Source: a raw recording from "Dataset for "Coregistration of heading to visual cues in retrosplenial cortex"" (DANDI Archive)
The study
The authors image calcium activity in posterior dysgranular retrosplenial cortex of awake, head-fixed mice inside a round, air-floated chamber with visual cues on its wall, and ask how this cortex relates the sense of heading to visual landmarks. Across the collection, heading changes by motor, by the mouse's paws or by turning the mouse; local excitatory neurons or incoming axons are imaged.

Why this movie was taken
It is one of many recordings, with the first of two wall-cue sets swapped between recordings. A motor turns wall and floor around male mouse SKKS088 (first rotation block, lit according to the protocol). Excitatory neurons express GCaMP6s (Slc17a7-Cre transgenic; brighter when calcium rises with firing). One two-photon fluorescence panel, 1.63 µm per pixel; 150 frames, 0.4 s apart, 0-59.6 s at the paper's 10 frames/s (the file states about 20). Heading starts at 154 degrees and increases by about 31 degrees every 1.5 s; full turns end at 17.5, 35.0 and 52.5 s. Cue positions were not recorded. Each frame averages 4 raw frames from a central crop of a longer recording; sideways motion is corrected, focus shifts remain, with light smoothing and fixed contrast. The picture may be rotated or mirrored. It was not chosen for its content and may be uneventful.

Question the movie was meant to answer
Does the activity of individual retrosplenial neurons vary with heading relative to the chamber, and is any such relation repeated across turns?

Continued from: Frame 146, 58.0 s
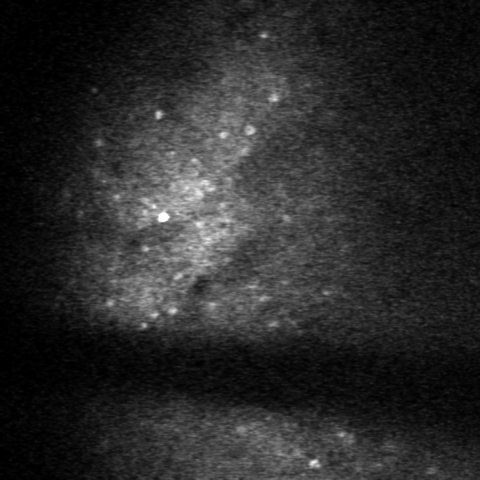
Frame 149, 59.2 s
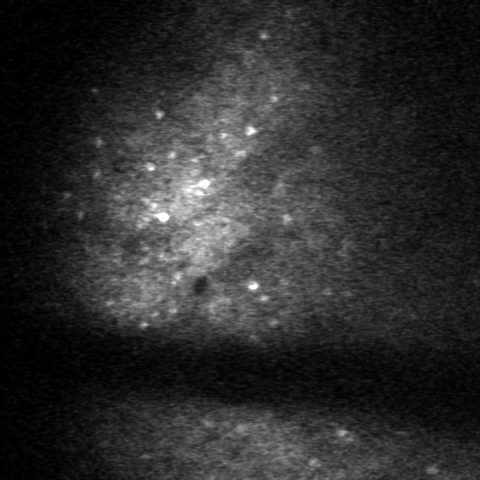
Excitatory firing probably rises in a neuron on the vessel gap's far side as heading advances from about 267 to 292 degrees. Its soma is weak at 58.4 s, bright by 58.8 s and still bright at 59.2 s, a rise compatible with several spikes loading GCaMP6s. Meanwhile a second-strip cell and cells along the dark band fade, so overall brightening cannot explain it. It lies where the original cell across the gap lay, the one that had just faded after 53.2 s, and not where the far-side cell of 42.4 s lay, so its broad preference near 115-190 degrees is weakened.

In the cluster, a lower cell brightens by 58.8 s, then its upper neighbour dominates at 59.2 s, so they probably fire separately. The ring-shaped neuron above dims, then returns brighter and more filled. Above the cluster, the bright cell nearest the opening pair, silent for most of the movie, reappears at 59.2 s. The tissue's texture is still slightly off its usual pattern, leaving a focus contribution possible. Across turns, evidence for repeated heading tuning remains mixed: one dark-band neuron repeated near 80 degrees three times, while most cells did not repeat.

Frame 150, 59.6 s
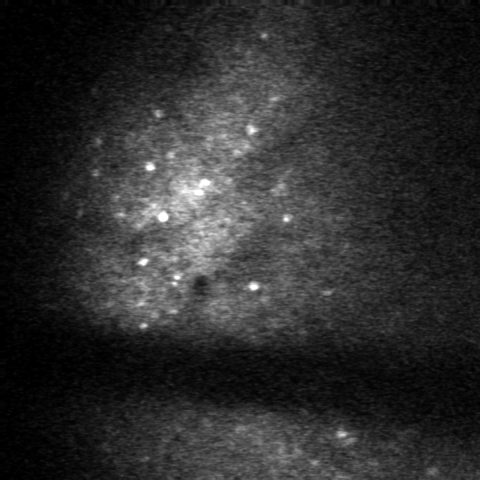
Several excitatory neurons appear to gain calcium as heading reaches about 300 degrees, but the imaged plane may also shift slightly. On the near side of the vessel gap, a soma weak at 59.2 s is saturated at 59.6 s, at the position of the first-turn row's end cell, and two small adjacent cells closer to the gap brighten from faint spots. Above the cluster, the bright cell nearest the opening pair rises further and saturates. Bursts of spikes can load GCaMP6s this fast, yet the large cluster cell loses its side extension and becomes round, as a different optical slice would show, and a small cell above it disappears within 0.4 s, faster than GCaMP6s usually clears calcium.

The far-side neuron stays bright, supporting the firing onset at 58.8 s. The row's end cell is back within its first-turn heading window, but it skipped that window on the two turns between, and the opening bright cell has now been on near 154, 330-350 and 300 degrees. The movie ends before persistence can be tested. Over three turns most neurons are not reliably tuned; the exception is the dark-band neuron that rose near 80 degrees every time, with a rotation-linked plane shift not excluded.

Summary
Excitatory neurons of dysgranular retrosplenial cortex fire sparsely here, and GCaMP6s reports the calcium each burst admits, fading over a second or more. The motor turns wall and floor around a fixed head, so visual cues and perhaps the floor signal rotation without matching vestibular input. Over three turns and part of a fourth, activity passed between small sets of neurons: a row of cells at 5-8 s, the opening close pair again in the upper cluster at 11-17 s, and two inner row cells from about 36 to 46 s. Neighbours often changed in opposite directions, which favours separate firing. Focus shifts, clearest at 10-13 s and weaker at 58-60 s, explain some joint losses.

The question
The movie answers partly: most neurons do not repeat, but one does. A neuron along the dark band, on the far side of the vessel gap, rose at 13.6, 30.0 and 47.6 s and peaked at 76-88 degrees on all three turns, staying bright between roughly 50 and 145 degrees. Its heading profiles correlate at about 0.9 between turns, and it also rose more weakly during the shared event at 57 s. Across about 140 cell-sized spots, activity agrees between turns better at the true heading than at nearly all shifted alignments, though the agreement is small; another recording from this mouse shows none. The opposite evidence is plain too. The cell across the gap was bright near 115-190 degrees each turn but also near 30-55 and 300 degrees on some. The row's end cell fired near 300 degrees on the first turn and at 59.6 s, but skipped two turns. A second-strip cell fired at 1-6 and 52-58 s, at overlapping headings, and was silent on the turns between. The fine texture between bright cells also partly repeats with heading, so either neuropil activity or the imaged plane follows the rotation. Few turns and saturation limit the rest.

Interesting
1. The dark-band neuron repeats near 80 degrees on three turns. It could prefer a wall cue or a heading, or a small tilt of the tissue that recurs with the rotation could bring it into the plane. That it repeats is fairly certain; tuning is moderately likely, because it fades while the texture change persists. Rotating the cues relative to the motor's start angle, with a calcium-insensitive fluorophore to track depth, would separate these.

2. The upper neuron's neighbour is saturated for most of the movie after 14 s, yet it shrinks and regrows on each turn, regrowing near 45-95 degrees. It could be firing persistently with a heading-related change, or holding high resting calcium while the plane moves. Confidence in the repeat is moderate; the cause is open. Unsaturated imaging and targeted recording of spikes would tell.

3. Several neurons and nearby neuropil brighten together at 56.8 s with no clear change in tissue texture, possibly through arousal or shared input. Confidence is moderate for a shared rise and low for its cause; one cell then vanishes too fast for calcium clearance. Pupil and face video alongside axial tracking would tell whether such events follow arousal or brain movement.

